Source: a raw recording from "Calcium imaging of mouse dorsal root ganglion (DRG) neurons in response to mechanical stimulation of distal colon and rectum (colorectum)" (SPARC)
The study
Colorectum, spinal nerves and attached T12 to S1 DRGs were removed from mice and kept in 32–34°C Krebs solution. The colorectum was distended (15 and 60 mmHg), sheared by mucosal flow (20–30 ml/min), then perfused with acidic hypertonic solution or inflammatory soup, to characterize afferent chemosensitivity and map the neurons.

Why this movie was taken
One recording of many, not chosen for its content. It shows a live T12 DRG of mouse 20200608 (female, 19.5 weeks, zymosan group); the file name indicates mucosal shear. VGLUT2 sensory neurons express GCaMP6f (brighter when calcium rises). Only a small share of a ganglion's neurons serve the colon. Widefield. Top: fluorescence, reduced in size. Bottom: same field, aligned, each spot's rise over baseline relative to its surroundings (black none, white 4%), lightly smoothed; it hides field-wide changes, and movement, focus shifts or debris can light it up. 175 frames, 0 to 34.8 s, one in 12 of 2100 kept, so brief events can be missed. Stimulus onset and scale are not recorded; the record's pixel size and frame rate do not fit this file, so timing is uncertain.

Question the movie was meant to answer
Do any neurons in this ganglion change calcium during the recording with colorectal shear, and if so which, where and when?

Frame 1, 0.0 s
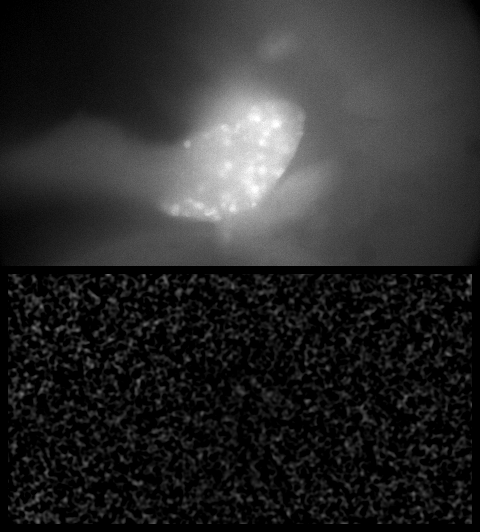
The T12 ganglion holds the cell bodies of sensory neurons whose axons run out to the body wall and viscera and, centrally, into the spinal cord; a few of them supply the colorectum. VGLUT2 marks glutamatergic neurons, a group that includes most nociceptors and many mechanoreceptors. When mucosal flow shears the gut lining, force-gated channels in a sensitive ending should depolarize it, and spikes would travel up the axon. DRG neurons are pseudounipolar, so spikes can also invade the soma, where voltage-gated channels admit calcium and GCaMP6f brightens. A soma signal therefore reports afferent firing at a distance. In similar whole-ganglion GCaMP6f recordings at 100 frames per second, single root-evoked spikes could be told apart up to about 4 Hz (PMC6513768); here, with only one frame in 12 kept and haze from deeper tissue, a single spike could still be missed. Zymosan, commonly used to inflame the colon and sensitize afferents, could lower thresholds here, but this recording alone cannot test that.

At this moment the neurons appear to be at rest. Dozens of round somata stand out within the ganglion, crowded along one margin and scattered through the half away from the dim trunk, probably spinal nerve or root. Their unequal brightness probably reflects expression, depth and resting calcium, not activity: the relative-rise map shows only fine noise, with no soma-sized spot over the ganglion. Whether flow has begun is unknown.

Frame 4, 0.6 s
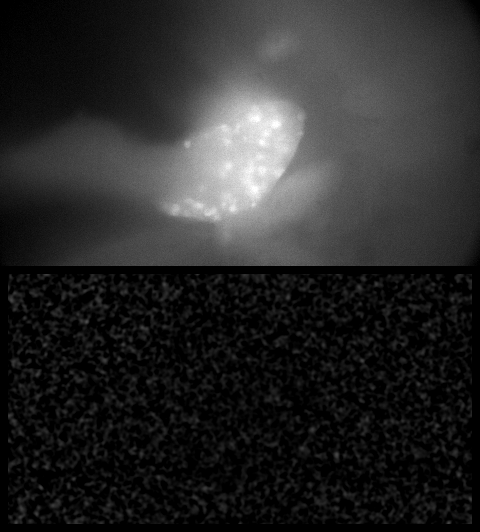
The ganglion's neurons stay quiet over these 0.6 s: the same somata keep the same relative brightness, and no soma-sized rise stands out in the relative-rise map over the ganglion. The map's grain is as common over empty bath as over cells and is fainter than in the first frame, so it is noise rather than calcium.

This fits the usual behaviour of intact sensory neurons, most of which fire little without a stimulus. GCaMP6f typically rises within tens of milliseconds and decays over several hundred, often longer in large somata, so a strong burst in this interval would probably have left a visible trace. Isolated spikes could still go undetected, as could a calcium change shared by the whole ganglion, which the map hides. The silence cannot yet be read as insensitivity to shear, because flow may not have started and few of these cells are likely to reach the colon.

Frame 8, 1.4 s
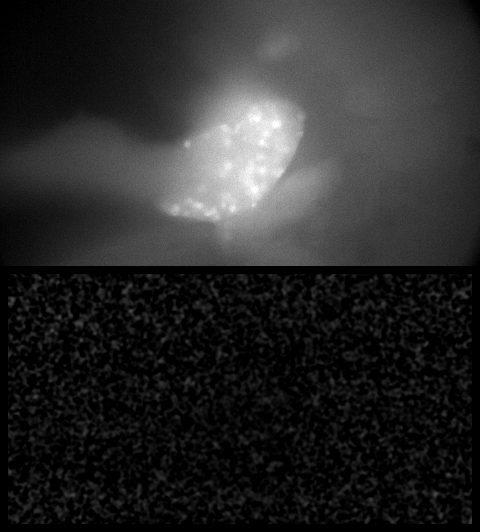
The ganglion's neurons remain quiet through 1.4 s. Both the crowded somata along the margin and those scattered through the body of the ganglion hold their relative brightness, and no soma-sized rise persists from one frame to the next in the relative-rise map. The grain there is, if anything, weaker over the ganglion than over the dim tissue and bath, as expected where more light makes the measurement steadier, so a lasting rise of about 1% in the light over a soma should stand out. That is not a 1% change in the cell: a typical soma here outshines the haze around it by only about 8%, so a small measured rise can hide a much larger change in the cell's own GCaMP6f signal.

The lack of visible bursting also bears on the zymosan treatment. In other work, inflammation can make some DRG neurons fire spontaneously, but no such activity is evident in the visible somata so far. Sensitization could still be present as a lowered threshold, which would show only once the endings are stimulated, and about a second is too short to rule out slow or sparse firing.

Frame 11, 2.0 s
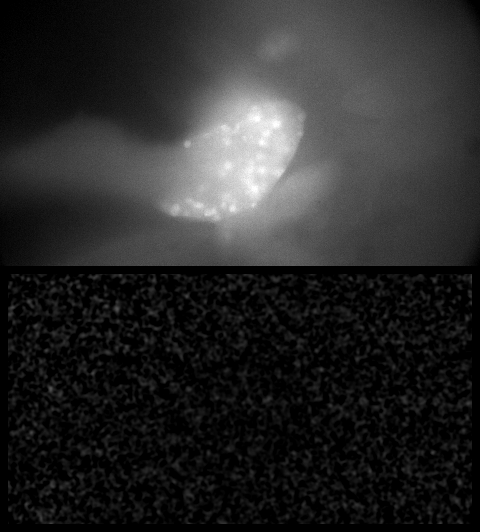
The ganglion's neurons show no detectable calcium response through 2.0 s. The crowded marginal somata and those scattered through the ganglion keep their relative brightness, and no soma-sized rise builds or persists over them in the relative-rise map. The faint specks that shift most between frames lie largely over bath and the dim trunk. They come and go without a fixed source, so they are noise, not conducted activity.

The trunk's lack of signal says little about its axons: spikes there are carried mainly by sodium and potassium currents, and the little calcium that enters thin, out-of-focus fibres would probably be invisible here. The somata remain the useful readout. Two seconds of quiet gives a steady baseline for judging later rises, but it cannot separate flow that has not started from colonic afferents that are few, out of focus or below threshold.

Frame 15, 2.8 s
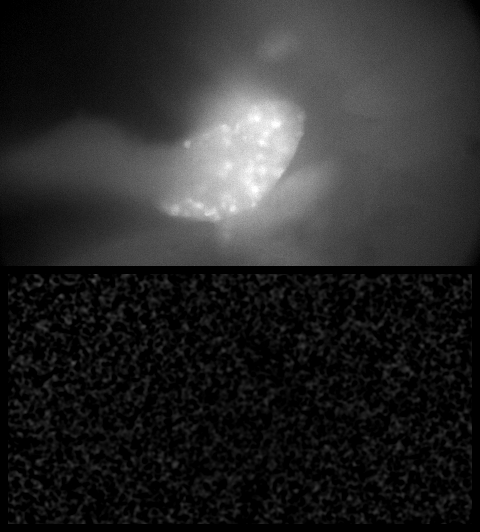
The ganglion's neurons still show no detectable calcium response through 2.8 s. The marginal cluster, the scattered somata and the lone soma at the ganglion's edge near the trunk all keep their relative brightness, and no soma-sized rise persists over them in the relative-rise map. The strongest flicker again lies over bath and trunk and changes pattern from frame to frame, so it is noise.

This quiet argues against a strong new burst in the visible somata, but not against all firing. A neuron spiking steadily can hold its calcium on a plateau, where entry through voltage-gated channels balances removal by pumps, exchangers and mitochondria. Such a cell would look merely bright and constant, and a rise-over-baseline measure could miss it. The brightest somata therefore cannot be assumed silent, only unchanging.

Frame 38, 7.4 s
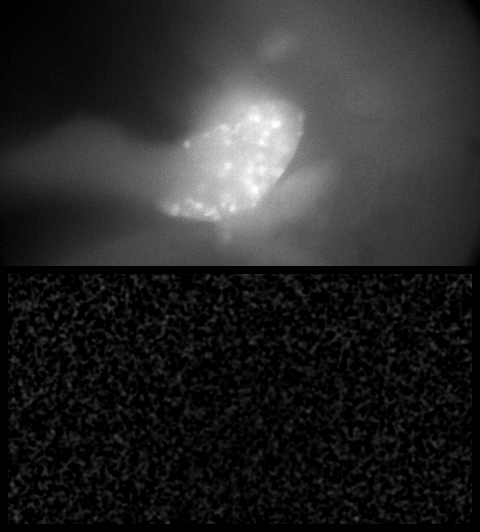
The ganglion as a whole remains quiet through 7.4 s, but one neuron probably has a small calcium rise. A soma among the scattered cells on the side away from the trunk starts to brighten at about 4.6 s, is highest from about 5.4 to 6.4 s at roughly 1% over its surroundings, and has mostly faded by 7.4 s. The spot keeps one soma-sized place for over a second and is the strongest rise in the ganglion, well clear of any flicker over bath. No other soma changes with it, and the marginal cluster is unchanged.

A rise spread over about a second does not look like a single spike, which would lift GCaMP6f within one frame here. It fits a short, slow train instead, with calcium entering through voltage-gated channels faster than pumps and exchangers clear it. In a related study of colorectal afferents, a transient was counted only if it reached 3% within 200 ms (PMC6513768), and this falls short. It also begins during a field-wide dimming from about 4.6 to 5.8 s, about 1% over the ganglion and nearly 3% over bath, so that dimming is optical and not a calcium change. The tissue does not shift, and the soma stays bright after the light recovers, so the dimming does not readily explain it. Whether the disturbance marks flow onset is unknown, so the rise could be evoked or spontaneous.

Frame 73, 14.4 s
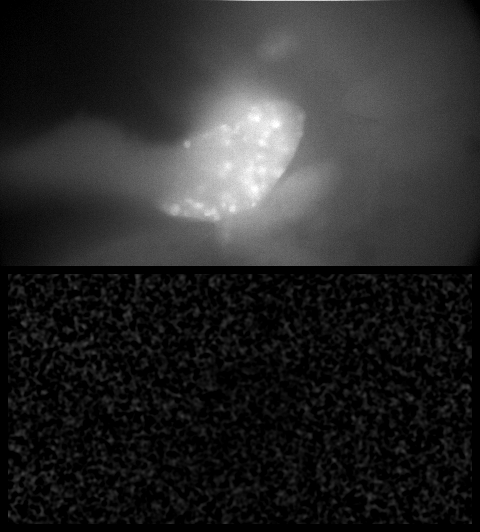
The ganglion's neurons show no new calcium response between 7.4 and 14.4 s. The marginal cluster, the scattered somata and the lone soma near the trunk keep the relative brightness they had at 7.4 s. The candidate cell on the side away from the trunk keeps a weak remainder of its rise, about 0.3%, until about 9 s, then sits at baseline without firing again. Such a slow tail would fit gradual removal of calcium by pumps, exchangers and mitochondria. A flicker at the ganglion's rim near 8 s has a matching dimming beside it, as a slight shift of a sharp edge would give, so it is not good evidence of a neuron firing.

If flow is already on, this argues against strong, slowly adapting firing in the visible somata, because repeated spikes should keep calcium raised. Rapidly adapting endings might fire only as flow starts. Anatomy may also matter: in mouse tracing, distal-colon afferents lie mainly in L6, with far fewer in S1 and T13 to L1 and only a scattering at T10 to T12, whereas T12 supplies more of the proximal colon (PMC11263295). T12 may simply offer few candidates in focus.

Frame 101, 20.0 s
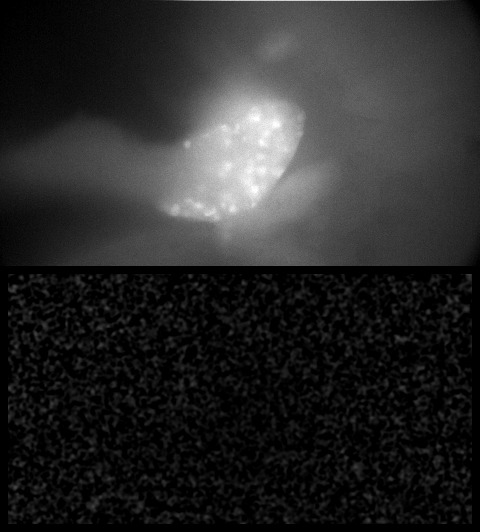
A second neuron probably shows a small calcium rise in this interval, while the rest of the ganglion stays quiet. A scattered soma nearer the trunk, several cell widths from the first candidate, brightens at about 15.0 s, holds a plateau of roughly 0.9% over its surroundings until about 17.4 s, and returns toward its earlier level by about 18 s. The tissue does not move and the light over the field stays steady, so neither readily explains it. The marginal cluster and the lone soma near the trunk keep their relative brightness, and the first candidate stays at baseline.

A plateau lasting over two seconds would fit a run of spikes in which calcium entry keeps pace with removal, more than one isolated spike. It is still small, and this soma also dims slowly through the recording, so confidence is moderate at best. If flow is on, the two candidates do not share a time course, as they might if one flow step drove both directly.

The kind of ending may help explain why so few cells change. T12 afferents would reach the colon through the splanchnic pathway. In mice that pathway has mucosal endings but lacks the muscular-mucosal class, which is found only in the pelvic pathway, and it also carries mesenteric and serosal endings that need strong probing or stretch (PMC6288476). Shear confined to the lining may therefore drive few T12 cells, but this recording cannot show which endings these somata have.

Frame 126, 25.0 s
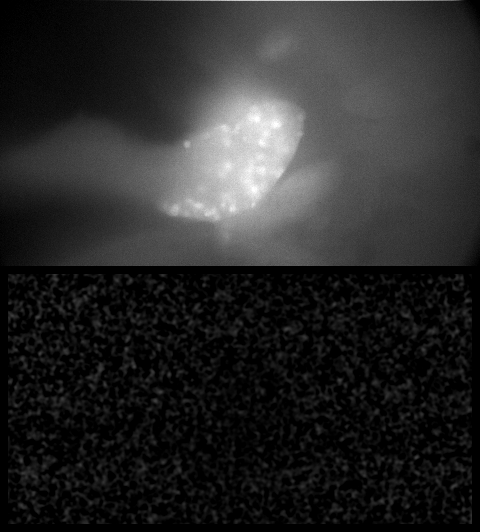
The ganglion's neurons show no detectable calcium response from 20.0 to 25.0 s. The marginal cluster, the scattered somata and the lone soma near the trunk keep their relative brightness, and no soma-sized rise holds its place over them in the relative-rise map. Neither earlier candidate, the one from about 5 to 6 s nor the one from 15.0 to 17.4 s, visibly repeats.

Slow conduction is unlikely to explain the quiet. Mouse colorectal afferents conduct in the C-fibre range (PMC6288476), but even at about 0.5 to 1 m/s a signal from the colon should arrive within a fraction of a second. What happens at the soma matters more: in a model of unmyelinated DRG neurons, the soma is electrically rather isolated from the axon's T-junction during a spike (PMC4686302), so spikes can pass toward the spinal cord without depending on the cell body. Sparse firing could therefore reach the cord yet leave little somatic calcium. This recording cannot separate that from silent endings.

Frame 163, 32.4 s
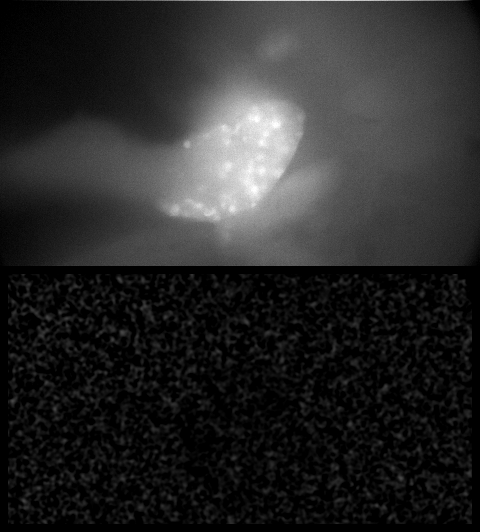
The ganglion's neurons show no detectable calcium response from 25.0 to 32.4 s. The marginal cluster, the scattered somata and the lone soma near the trunk keep their relative brightness, and no soma-sized rise holds its place over them. The cell that brightened at about 5 to 6 s flickers for two or three frames near 27.8 s, no more than other places do by chance, and the cell from 15.0 to 17.4 s does not repeat. A faint patch at 32.0 s lies in the blurred glow just outside the ganglion, away from any visible soma, and is gone by 32.4 s, so it is not evidence of a neuron firing.

Some colonic afferents in mouse work are "silent": about a third of splanchnic afferents ignore mechanical stimuli in naive animals, and zymosan lowers that share as some become mechanosensitive (PMC6288476). Such cells could be among these somata, but quiet alone cannot identify them. Nor does this recording show that most of these neurons are able to respond, because no stimulus here has produced a strong rise. Responses to distension or chemical stimuli would help separate shear-insensitive cells from cells that do not supply the colon.

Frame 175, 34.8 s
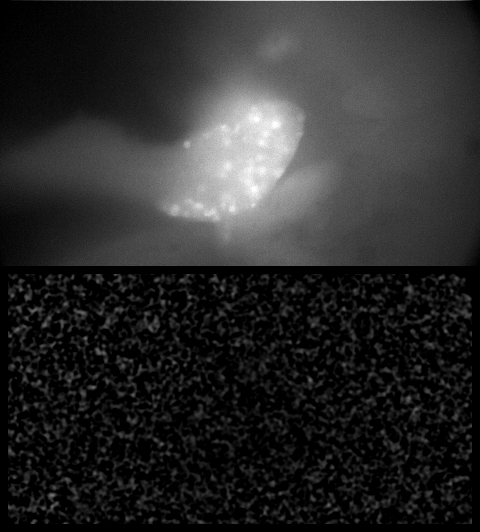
The ganglion's neurons end the recording with no detectable calcium response. From 32.4 to 34.8 s the marginal cluster, the scattered somata and the lone soma near the trunk keep their relative brightness, and neither earlier candidate visibly repeats. The stronger grain at 34.8 s covers bath and tissue alike, as in the first frame, so it is probably an end effect of the smoothing, not a burst of firing.

In mice with colonic inflammation, satellite glia around different neurons become more strongly coupled by gap junctions, and a minority of neurons couple to each other (PMC4602093), which might let neighbours fire together. No adjacent somata brighten together here, even in the crowded marginal cluster, and the two candidates lie well apart and differ in time. With so little firing to spread, coupling is untested.

Across the recording, then, no neuron shows a strong response to shear. Two scattered somata show small, separate rises of about 1%, at about 4.6 to 9 s and 15.0 to 17.4 s, and neither can be tied to flow. That fits few colonic or shear-sensitive cells in view, subthreshold drive, or flow that never began during the recording.

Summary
Sensory neurons in the T12 ganglion send one axon branch to the body wall or viscera and another to the spinal cord. When shear opens force-gated channels in a sensitive colonic ending, spikes should travel up the axon. If they invade the soma, voltage-gated channels admit calcium and GCaMP6f brightens, until pumps and exchangers clear it.

The visible neurons stayed almost entirely quiet. The crowded marginal somata, most scattered somata and the lone soma near the trunk kept their relative brightness from 0.0 to 34.8 s. Two scattered somata probably had small rises of about 1% over their surroundings. One, on the side away from the trunk, climbed from about 4.6 s, was highest at about 5.4–6.4 s and faded by about 9 s. The other, nearer the trunk, was raised from about 15.0 to 17.4 s. Other flicker was no larger than that over bath or lay at the ganglion's rim. The whole field dimmed briefly at about 4.6–5.8 s, bath included, so that was optical. Strong, sustained firing is therefore unlikely in these somata, but sparse spikes, a steady calcium plateau or a ganglion-wide change could be missed.

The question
No neuron shows a strong calcium change. Two scattered somata show weak, separate ones, at about 4.6–9 s and 15.0–17.4 s, both clear of the noise but below the 3% within 200 ms that a related study required of a transient (PMC6513768). Neither can be attributed to shear. The kymograph crosses bath, not neurons, so it adds no evidence. Companion recordings from the same mouse show what a clear response looks like: one L1 soma rose by about 4–5% three times in a shear recording, and one soma of this T12 ganglion appeared to rise by about 4% near the end of a distension recording. Larger responses would therefore probably have been seen here. Whether these cells ignore shear remains unanswered, because flow onset is unknown, few cells probably supply the colon, and one frame in 12 was kept.

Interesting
1. The two small rises lasted seconds, longer than expected from a single spike, so short, slow spike trains are a fair guess. Each soma adds only about 4% to the light over its surroundings, so a 1% rise may be a sizeable change in the cell. Confidence is moderate that they are real and low about their cause; the first also overlaps the field-wide dimming. Full-rate traces from repeated trials with marked flow onset would test both.

2. Brief field-wide dimmings like the one at 5.2 s also occur in the L1 shear recording (about 6.4 s, a second or so before its first soma response) and in an L6 distension recording (about 10.6 s), but not clearly in the two T12 distension recordings. They might mark an operator or valve event near stimulus onset, though this is only a guess. Comparison with the stimulus log would settle it.

3. Bright somata crowd one margin, while the part nearest the trunk shows few. Somata may lie at the ganglion's periphery with axons filling the rest, or expression and focal depth may differ. The pattern is clear; its cause is uncertain. Cleared-tissue imaging with a neuronal marker, VGLUT2 and a colonic retrograde tracer would separate these and show whether colonic cells cluster there.

4. No obvious spontaneous bursting appears despite the zymosan group. Sensitization, if present, may act through lowered thresholds rather than ongoing firing. Confidence is moderate that strong bursting is absent, low about the mechanism. Longer baselines in zymosan and control ganglia, followed by graded distension and a final depolarizing high-potassium test, would check this and confirm that the cells can respond.

